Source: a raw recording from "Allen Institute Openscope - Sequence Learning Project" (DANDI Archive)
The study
Head-fixed mice on a running wheel passively watch three 2 s natural movie clips (A, B, C) while two-photon microscopy images four visual cortical areas at two depths each. It asks whether cortical neurons come to predict a learned sequence, and whether this is common to several areas.

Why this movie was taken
It is one of many recordings, not chosen for what it shows. It is an excerpt 29 min into a training session with no earlier A-B-C session on record: repeats 293-303 of 500 in fixed order. Awake female mouse 688425, 145 days old (Cux2-CreERT2;Camk2a-tTA;Ai93), anteromedial visual cortex (AM), 275 µm deep. GCaMP6f in upper-layer excitatory neurons brightens when a cell fires. Left: fluorescence, fixed contrast. Right: dF/F against each pixel's median in this clip, black 0% to white +78%, so steady brightness is hidden; flickering speckle is noise. 142 frames over 59.32 s (about 0.42 s apart), each averaging 4 raw frames, which blurs fast events; smoothed; motion-corrected by the authors. Pixels 1.21 µm. Clips run back to back: C starts at 0.8 s, A at 2.8 s, B at 4.8 s, and so on. Recorded running speed is 0 throughout.

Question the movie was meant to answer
Which cells change in fluorescence, when, and does this bear any relation to the clips in the repeated sequence?

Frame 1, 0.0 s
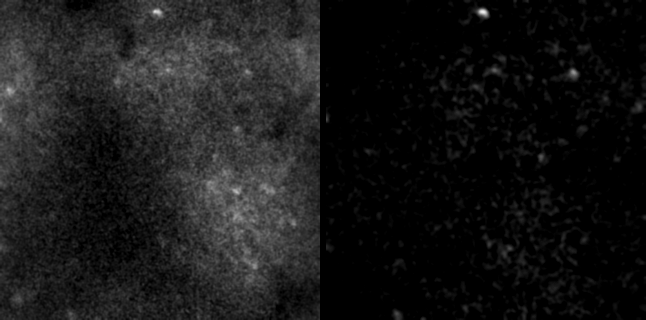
Excitatory neurons in the upper layers of AM, a higher visual area, are being watched at about the layer 2/3-4 depth while the mouse sits still. They receive input from primary visual cortex, other cortical areas and thalamus, and each spike opens voltage-gated calcium channels. GCaMP6f binds the incoming calcium and brightens, then fades over several hundred milliseconds, so a cell's brightness lags and smooths its firing. The diffuse glow between cells probably comes mostly from labelled dendrites and axons, and the broad dark zone is probably shadowed by a surface vessel, so silence there is weak evidence of inactivity.

The experiment asks whether cells lock to one clip, or come to anticipate the next, as A-B-C recurs every 6 s. By now the mouse has seen almost 300 repeats, so adaptation could also have thinned the responses.

Activity is sparse at this moment, late in clip B. One soma-sized spot at the field's edge is well above its own median and also bright in raw fluorescence, so that neuron has probably just fired a burst. A second cell is modestly raised, and a few others barely exceed the noise. Most cells are near baseline. One frame cannot tie this firing to clip B; it would have to recur in later cycles.

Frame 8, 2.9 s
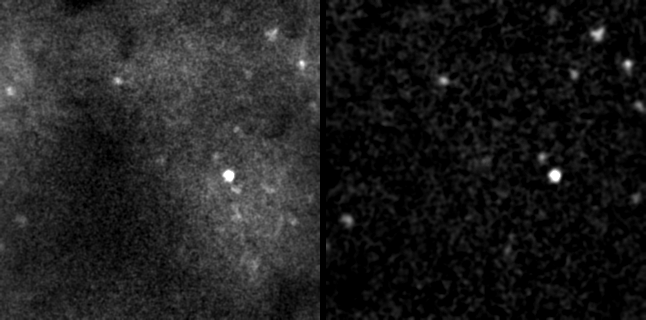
During clip C a few scattered neurons fire while most of their neighbours stay quiet. One neuron dominates: it rises slightly at 0.4 s, before C begins, then climbs steeply between 0.8 and 1.7 s and stays above the display ceiling through 2.9 s. Probably it kept firing, since GCaMP6f usually fades faster than that, but saturation could hide a slow decay from a very large burst. A faint process reaching from its soma at 1.7 and 2.1 s is probably a dendrite filling with calcium as spikes spread back into it.

Other cells follow their own timing. The edge neuron from the first frame fades, one on the far side is up by 1.7 s and wanes by 2.9 s, and another joins at 2.1 s and persists. Four more appear at 2.9 s, including the dominant cell's immediate neighbour. That is too close to A's onset to be a clear response to A; late C, anticipation or spontaneous firing all fit. Later cycles must show whether this order repeats.

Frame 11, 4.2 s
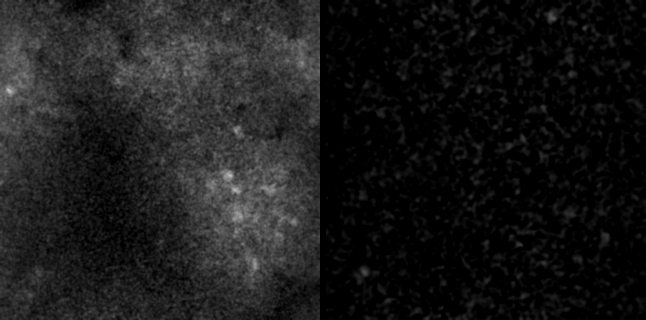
The active neurons fall quiet during clip A, and by 4.2 s almost none stands clearly above its own median. The dominant cell drops below the display ceiling by 3.4 s, is faint at 3.8 s and is back at baseline by 4.2 s. That decline fits calcium being pumped out and unbinding from GCaMP6f once strong firing stops. Such a quick fall supports firing sustained through much of C and ending near the C-A switch, rather than slow decay from one burst.

Its immediate neighbour behaves differently, rising from 2.9 to 3.4 s as the dominant cell fades, so it has its own spikes and is a candidate for early-A firing. An edge cell also rises slightly, and both are gone by 4.2 s.

The background dims slightly too, perhaps from less neuropil activity or a small focus shift. Steady cells remain visible, so lost focus alone is unlikely to explain the silence. A may drive few cells here, but one pass cannot show that.

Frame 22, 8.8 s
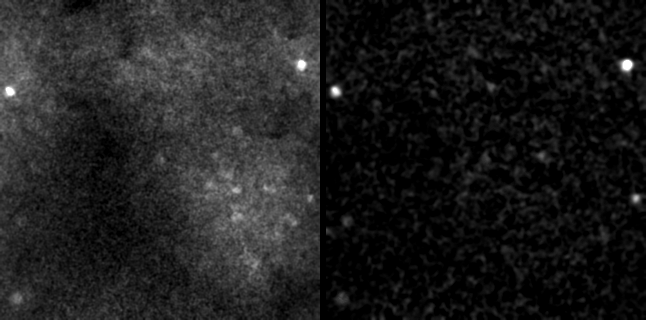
Small, shifting sets of neurons fire through clip B and the second pass of C, rather than the whole population responding together. The quiet of late A lasts to 5.0 s, just after B begins, and breaks by 5.5 s, when three neurons are clearly up, one near the display ceiling. That strongest cell decays to near baseline by 6.7 s, fitting a brief burst early in B. The dominant cell's immediate neighbour is still raised at 6.7 s and weak by 7.2 s. The third stays up into C and fades by 8.0 s, so its firing does not stop cleanly at the clip change.

During C the far-side cell from the first C fires again, peaking at 8.0 s and nearly gone by 8.8 s. Both peaks come 0.9-1.2 s into the clip, a first hint of repetition. The dominant cell itself stays silent through this C, which weakens the idea that it reliably follows that clip.

Two edge neurons, one just stirring at 8.0 s, are very bright by 8.8 s, as A starts. Most of that rise probably reflects spikes late in C. Anticipation of A remains possible, but so does late-C drive or chance firing.

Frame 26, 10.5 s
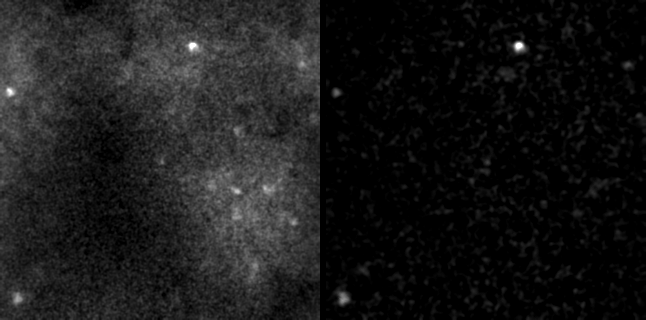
Clip A's second pass brings a handover between neurons rather than silence. One of the two bright edge cells is already fading from 8.8 s and is faint by 10.5 s, so its strong firing probably ended near the C-A switch. The opposite edge cell brightens further at 9.3 s, stays high at 9.7 s and then falls, so it probably spiked into early A. A weaker edge cell also peaks at 9.3 s and is gone by 10.1 s. It is the edge cell that rose at 3.4 s in the first A, so it has now peaked about half a second into A twice and becomes an early-A candidate.

As these fade, another neuron just stirs at 10.1 s and fires strongly by 10.5 s, about 1.7 s into A, while a corner cell also strengthens. The same phase of the first A was quiet, which weakens the earlier idea that A drives few cells here. Late-A drive, anticipation of B, or spontaneous firing could explain the new burst; recurrence in the next A would favour a link to the sequence.

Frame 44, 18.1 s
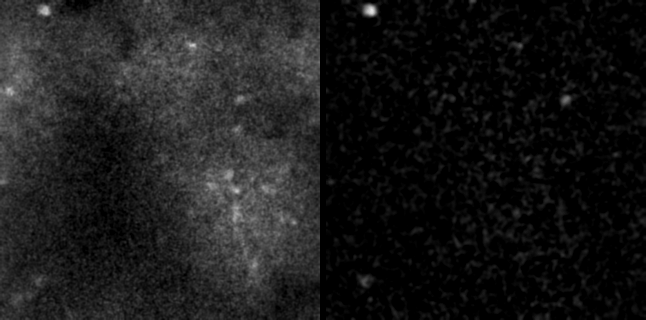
The cortex now shows several recurrences, although most neurons still take turns in changing sets. The cell that fired brightest early in B at 5.5 s fires again in the next B. It is already up at 10.9 s, dips at 11.8 s, peaks at 12.2 s, stays strong at 13.0 s just after C begins, and is quiet by 14.3 s. At 18.1 s it is raised for a third B in a row. That makes it a candidate B cell with loose timing, and its rise at the A-B switch leaves little time for B's images alone to start it.

The late-A neuron from 10.5 s is raised again at 15.6 s, earlier in A and more weakly, and is faint by 16.8 s, so its link is to A rather than to the moment before B. The early-A edge cell also rises for a third time, at 15.1 s.

In C the far-side cell is up again at 13.9 s, its third C running. The neuron that dominated the first C returns, very bright at 14.3 s after missing the second C. By 15.6 s it is near baseline while its neighbour exceeds the ceiling, so the two fire separately. The corner cell does not recur at 16.8 s; a nearby cell fires instead. Chance remains possible, but so many matches make it less likely.

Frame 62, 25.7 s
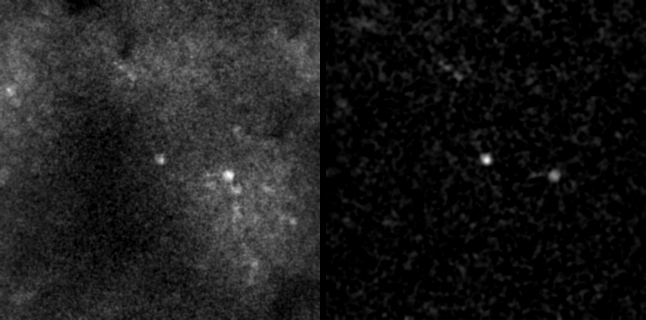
Neurons keep firing in turn through another full cycle, and clip A now has a recurring cell. The neuron that fired in the last two As exceeds the display ceiling at 21.0-21.5 s, 0.2-0.7 s into A, and is bright at 21.9 s. It is weaker but still up at 23.1 s, just into B, probably mostly lingering calcium. The early-A edge cell also peaks at 21.5 s, its fourth A running.

Of three neurons raised at 18.1 s in B, only the candidate B cell is raised again at 24.4 s. First it strengthens into C, dips by 20.2 s and fires afresh at 20.6-21.0 s across the C-A switch; the second time it is weak and gone as C begins. If B drives it, the drive is loose, and ongoing cortical activity may set how long it lasts. Another edge neuron is bright at 22.7-23.1 s and near baseline by 24.4 s; it also fired early in B at 11.4 s.

Late in B the neuron that dominated the first C exceeds the ceiling, so it is not confined to C. It has fallen but stays raised at 25.7 s, with a faint process beside it that is probably a dendrite, while a separate neuron fires nearby. Still, no clip recruits the population as a whole.

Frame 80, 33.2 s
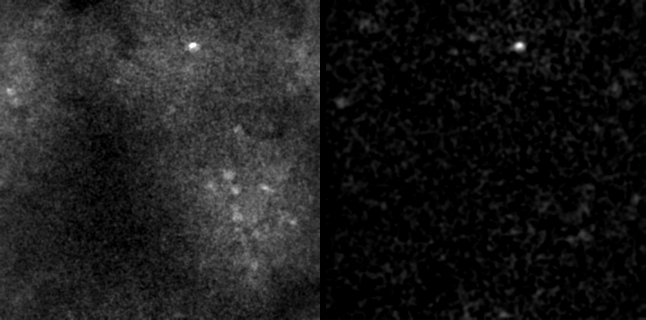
Individual neurons keep taking turns to fire, and one now follows clip A closely. It rises at 27.3 s, peaks at 27.8 s, is near baseline at 29.4 s, and is bright again at 33.2 s, 0.3 s into the next A. It is the soma that fired at 10.5, 15.6 and 21.5 s, so it has fired in five As in a row, the last four within the clip's first second. Drive by an early scene of A fits best, but the fixed order leaves anticipation possible.

The dominant neuron of the first C, with its probable dendrite, surges above the display ceiling at 26.1-26.9 s, from mid-C to A's onset, so it fired a fresh burst rather than simply losing calcium left from B. It dips at 27.8 s and fires again at 28.2-28.6 s, within A, before reaching near baseline at 29.4 s. It stays quiet late in the next B (30.7 s), rises more weakly mid-C (31.6-32.0 s) and is gone at 33.2 s. Bursts in all three clips suggest largely spontaneous firing with at most a loose link to B or C.

The candidate B cell fires across the B-C switch (30.7-31.1 s), its fifth B running but later than before. A corner cell fires around the C-A switch. Most of the population remains silent, so no clip recruits it as a whole.

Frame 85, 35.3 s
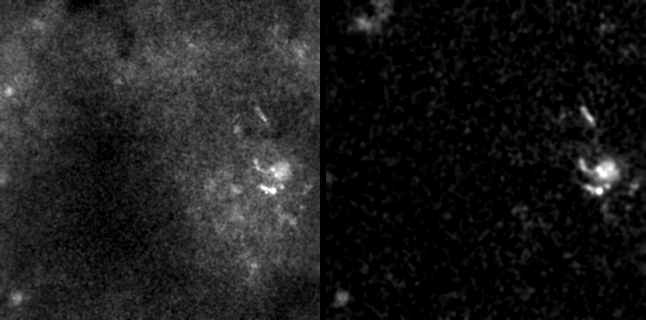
A neuron and its branches fill with calcium almost at once as clip B gets under way, the most extensive single event so far. Only a faint, diffuse rise marks the site at 34.5 and 34.9 s. By 35.3 s, 0.5 s into B, a broad body, a curved process joined to it and beaded segments beside it are all bright, along with a detached rod farther off. They probably belong to one cell whose burst spread back into its dendrites, perhaps with dendritic calcium spikes; co-active neighbours are possible. A focus shift is unlikely, because the rest of the field barely changes. This could be a response to B's onset, but nothing comparable stood out in earlier Bs.

The candidate A cell brightens further at 33.7 s, fades by 34.1 s and is gone by 34.9 s, so it did spike within A rather than only before it. An irregular corner patch, perhaps several cells or neuropil, rises late in A and then wanes.

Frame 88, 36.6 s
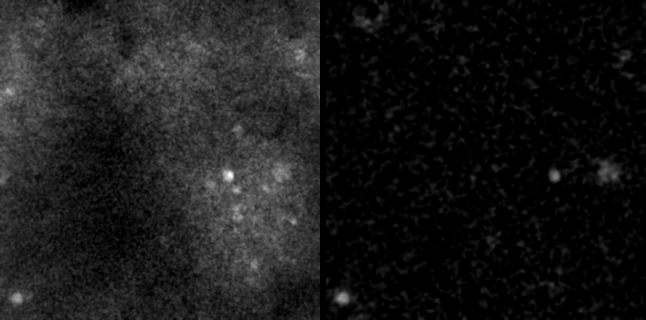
The neuron that lit up with its branches at B's onset now clears its calcium, thin processes first. The beaded, curved and rod-like processes mostly vanish by 35.8 s, while the broad body falls more gradually, from about 70% above its median at 35.3 s to about 20% at 36.6 s. Thin dendrites have more membrane for their volume and clear calcium faster than somata, so this order fits one cell's burst that spread through its dendrites. Steady somata nearby keep their brightness and sharpness throughout, which makes axial movement an unlikely explanation. Co-active neighbours remain possible, especially for the detached rod.

Other neurons keep separate timing. A corner neuron strengthens by 35.8 s and stays raised, probably through spiking in B. An edge neuron peaks at 35.8 s and is gone by 36.6 s; it also fired early in B at 11.4, 23.1 and 29.4 s, which makes it an early-B candidate. The neuron that dominated the first C, dim at 35.3 s because it was silent, becomes bright again by 36.6 s late in B, so it probably fired once more.

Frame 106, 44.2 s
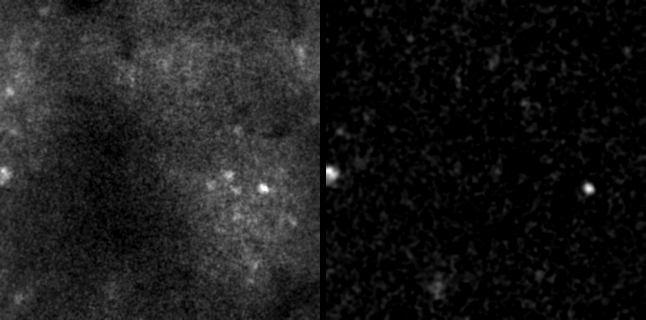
Clip A again recruits its recurring neuron: silent at 39.1 s, it is bright by 39.5 s, 0.6 s into A, and fades over about a second, its sixth A in a row. The near-silence at 39.1 s therefore covers only A's first moments, before such a response has time to show.

The dominant neuron of the first C fires loosely around B. After its brief rise at 36.6 s it drops to baseline at 37.0 s, bursts again into C (37.4-37.9 s) and is quiet through A. It then rises around the next B's onset, exceeds the display ceiling by 41.7 s, is still above it at 42.9 s, just into C, and is gone by 44.2 s. Having burst in all three clips, it is not a clean B cell.

The lower corner neuron stays raised almost continuously from 35.3 s into A (40.4 s) and again at 42.1-43.3 s, so it follows no single clip. In the opposite corner, a cluster with a diffuse halo rises late in A (40.4 s), probably overlapping the patch that rose in the previous A. One soma there surges into B while its neighbours fade, so the cluster is not one unit.

One neighbour of the dominant neuron fires in C at 38.3 s. A different one fires at 42.9 s, as the dominant neuron fades, and outlasts it; an edge neuron joins by 44.2 s.

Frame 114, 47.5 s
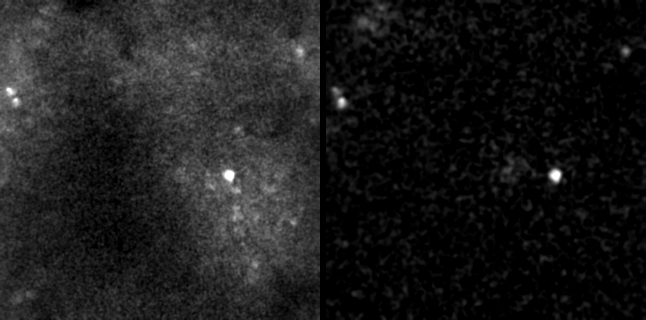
The sequence passes through another lull at the C-A switch, then several neurons restart separately late in A. The two neurons active at 44.2 s have both dimmed by 44.6 s and are near baseline by 45.4 s, which fits calcium clearing after they stopped spiking before A began. The recurring A neuron stays silent through this clip, its first miss after six As, so even the best link to the sequence is not obligatory.

An edge neuron jumps above the display ceiling by 46.3 s, 1.4 s into A, stays there at 47.1 s and is weak by 47.5 s. It rose weakly late in the previous two As as well (34.5 and 40.4 s), so it becomes a late-A candidate. A corner neuron at the far side fires more briefly. The diffuse corner cluster also brightens late in A for the third time running, another candidate for a repeating signal.

The dominant neuron of the first C gives a brief pulse at 45.0 s, just as A starts, then builds at 46.3-46.7 s and is above the ceiling 0.2 s into B. A third strong burst near B in a row suggests a link, but starting within A means B's images alone cannot trigger it; late-A drive, anticipation or chance remain possible. One of a pair of adjacent edge somata fires only after B begins.

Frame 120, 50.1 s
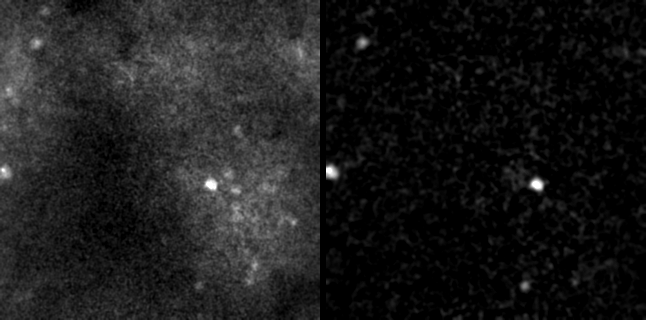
Firing passes from the dominant neuron to a new set of cells as clip B gives way to C. That neuron is already dimming 1.1 s into B and is at baseline by C's onset, unlike the previous cycle, when it lasted into C, so its firing shifts within the sequence rather than locking to one moment.

Beside it, a body with a diffuse halo brightens at 48.0 s and fades over about a second, probably calcium in a neuron and surrounding neuropil. It lies on the other side of the dominant neuron from the branched cell that fired at 35.3 s, so it is a different source. A few faint beads farther off, gone by 48.4 s, are probably processes filling briefly with calcium.

During C, a corner neuron peaks at the switch and another cell at 49.6 s, while one of the adjacent edge pair fires again. By 50.1 s an edge neuron and a close neighbour of the dominant neuron have risen abruptly, 1.2 s into C. The edge neuron is the one active at 44.2 s, and it also fired 1.3 s into C at 26.1 s, so it becomes a C candidate. The neighbour is not the one seen at 44.2 s; it last fired in C at 38.3 s.

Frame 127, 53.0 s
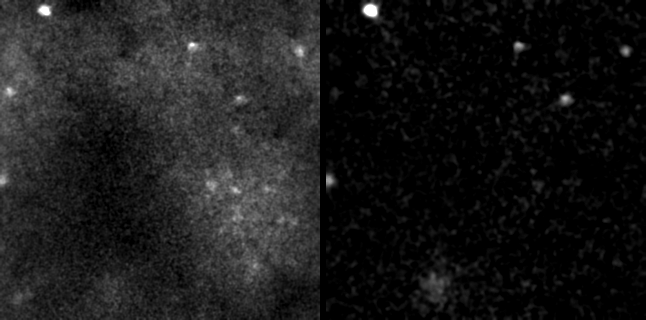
Several neurons fire across this C-A switch, so my earlier view that A's onset is regularly a lull now looks wrong. The recurring A neuron returns after its one miss: it climbs from 50.9 s, stays high at 51.3-52.2 s and then decays, so its main firing again falls in the clip's first second or so. The late-A edge neuron from 46.3 s also fires, slightly earlier in the clip (51.7-52.2 s).

The dominant neuron's neighbour stays above the ceiling from 50.1 to 51.3 s, 0.4 s into A, then fades by 52.6 s, so its firing probably outlasts C. The neighbour that fired at 44.2 s is separate and rises more weakly late in C (50.5 s). The edge C candidate is faint by 50.9 s, while a second edge neuron fires in late C and wanes through A.

The corner-cluster soma builds from 50.9 s to above the ceiling around B's onset, so it was driven well before B appeared. The candidate B cell of the first half pulses at 50.9 s and again at 53.0 s, near two successive clip changes, which could be chance.

The dominant neuron is still quiet at B's onset, weakening the idea that it reliably anticipates B. A diffuse patch now rising is probably neuropil or an out-of-focus cell.

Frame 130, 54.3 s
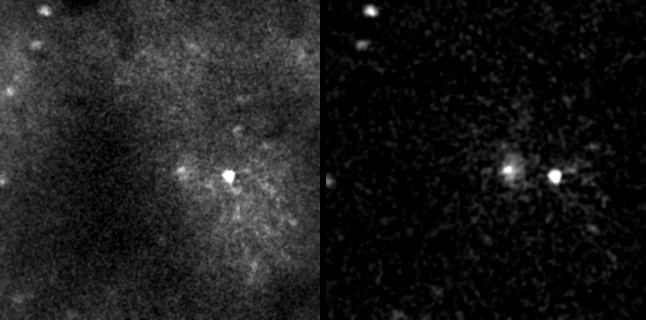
The dominant neuron fires strongly again in B, its fourth burst around B in a row. It has been silent since 48.8 s and dim in raw fluorescence early in B; it rises at 53.9 s, 1.0 s into the clip, and exceeds the ceiling by 54.3 s. Other somata keep their brightness, so real spiking explains its return. This late start weakens the idea of anticipation and favours loose drive by B, though its bursts in A and C earlier leave chance possible.

Beside it, the haloed body seen in the last B at 48.0 s brightens again at nearly the same phase, peaking at 54.3 s. That makes it a second B candidate with only two matches, perhaps a neuron with active surrounding neuropil.

Elsewhere, the corner-cluster soma that built up through A stays high into B and only then declines. A close neighbour rises separately and peaks at 53.9 s, while the candidate B cell of the first half peaks at 53.4 s and is silent by 54.3 s. The diffuse patch also fades.

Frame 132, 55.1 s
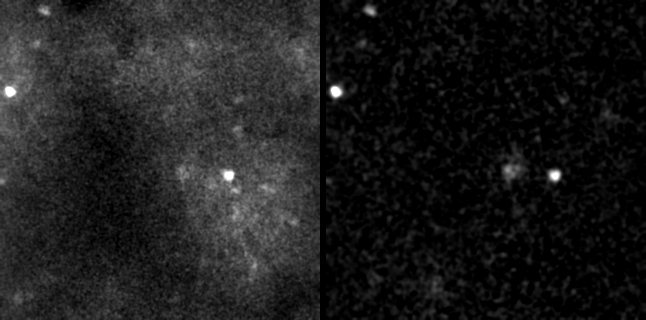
As clip B gives way to C, one edge neuron starts firing abruptly while the cells active in B run down. Near its own median at 54.7 s, it exceeds the display ceiling by 55.1 s, 0.2 s into C, so a strong burst probably fell within a few hundred milliseconds of the switch. A response to C's opening fits, but spikes at the end of B would look the same. In the previous cycle it fired late in C instead (50.5 s), which argues against tight locking.

The dominant neuron stays above the ceiling through the end of B and shrinks only slightly by 55.1 s. It probably spiked to about the clip's end, with lingering calcium carrying the signal into C, as at 42.9 s.

Its haloed neighbour dims as a whole: compact core and diffuse glow fall in parallel, each to about half or less of its level at 54.3 s. That fits calcium clearing from one soma and the neuropil around it after a shared burst. The corner neuron and its close neighbour also fade, fitting calcium clearance after firing in A and B.

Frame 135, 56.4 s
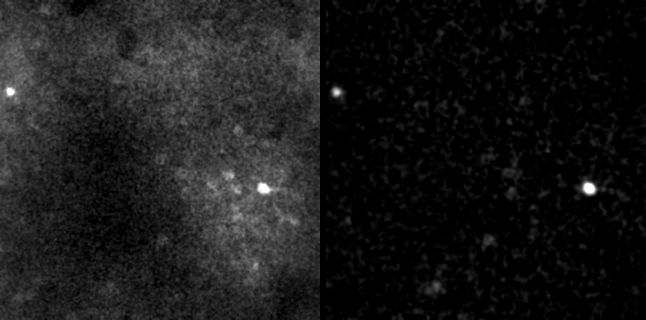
Firing passes during clip C from the dominant neuron to a nearby cell. The dominant neuron drops sharply by 55.5 s and is at its own median by 56.0 s, although its soma remains visible in raw fluorescence. Real calcium clearance therefore explains this better than loss of focus, and its strong spiking probably stopped near the B-C switch.

The nearby neuron is quiet at 56.0 s but exceeds the display ceiling by 56.4 s, 1.5 s into C, so it probably fired a dense burst within the last few hundred milliseconds. It is the neighbour that fired from 42.9 s and more weakly at 50.5 s, distinct from the one that dominated at 50.1 s. This is its third C in a row, but its onsets range from C's first moment to 1.5 s in, and most earlier Cs lacked it, so the link is loose. Anticipation of A, still 0.5 s away, or chance remain possible. The edge C candidate, up about 1.2 s into C at 44.2 and 50.1 s, rises only weakly this time (56.0 s).

The edge neuron stays high through 56.0 s and then declines, so it probably kept spiking into C. A diffuse patch and one soma rise briefly and weakly, while the corner cell fades.

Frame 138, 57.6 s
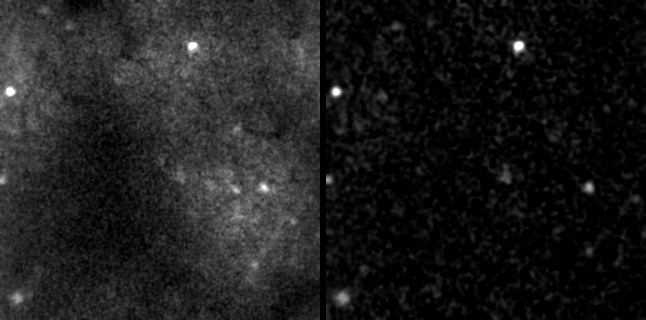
Clip A again brings up its recurring neuron, while the neighbour active in C stops firing. The A neuron is up at 57.2 s and above the ceiling by 57.6 s, 0.7 s into the clip. It has now fired in eight of the ten As shown, mostly within the first second, the movie's clearest link to the sequence. The early-A edge cell, after several silent As, also peaks at 57.2 s and wanes, close to its earlier phase.

The neighbour active in C is still above the display ceiling at 56.8 s, drops by 57.2 s and is weak by 57.6 s, fitting calcium clearance after strong spiking ends near the switch.

The edge neuron that was declining brightens again above the ceiling by 56.8 s, which needs fresh spikes around the end of C. This second burst weakens the idea that it responds specifically to C's opening. A corner cell also strengthens by 57.6 s. One of the cells that favoured early B, at the opposite edge, peaks at 57.2 s in A instead, so its phase is loose.

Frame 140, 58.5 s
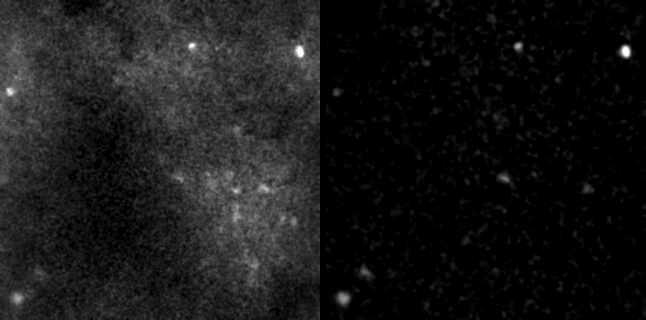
The late-A edge neuron takes over as the recurring A neuron runs down. It is near its own median at 57.6 s, clearly raised by 58.1 s and above the display ceiling by 58.5 s, so spikes probably kept adding calcium between 1.0 and 1.6 s into A. B has not begun, so B's images cannot be the cause. It is the soma that fired late in A at 46.3 s and somewhat earlier at 51.7 s, and weakly late in the two As before those. That makes five As running, with growing strength. A late scene of A or anticipation of B would both fit. It lies far from the diffuse corner cluster, which stays quiet, so that is a separate signal.

The recurring A neuron stays bright through 58.1 s and falls steeply by 58.5 s, so its strong firing probably stopped mid-clip rather than at a switch. Within this clip the two neurons thus fire in order, one early and one late. The edge neuron that burst twice and the neighbour active in C keep fading as calcium clears. The lower corner neuron stays raised, probably with some continued spiking, and a close neighbour weakly joins it, as it did weakly late in several earlier As.

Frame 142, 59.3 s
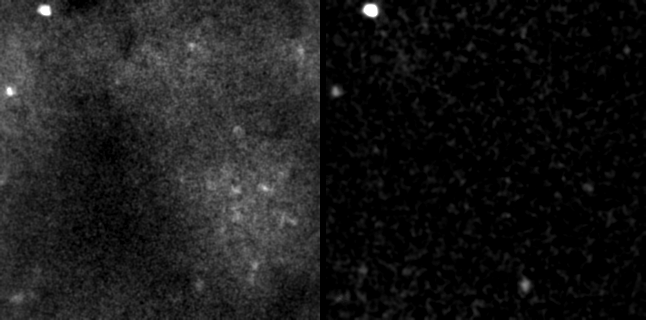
Firing passes to two new neurons around the A-B switch as the late-A cell runs down. One, the corner-cluster soma that surged into B at 41.2 s and 53.0 s, is silent at 58.5 s, bright by 58.9 s and well above the display ceiling at 59.3 s, 0.4 s into B, so it probably kept spiking into the clip. A second, near the opposite edge, rises more weakly alongside it. Both are already up at about B's onset, which leaves little time for visual delay and indicator rise, so spikes late in A probably contributed; frame averaging makes the onset uncertain.

The late-A neuron drops sharply by 58.9 s and is almost at baseline by 59.3 s, fitting calcium clearance after a brief burst. The lower corner neuron and its neighbour also fade.

The excerpt ends before the dominant neuron's most recent phase, about 1 s into B, so its quiet is no test. Overall, firing is sparse and most cells take turns, but a minority return at the same phase of the sequence, above all the neuron that fired in eight of ten As.

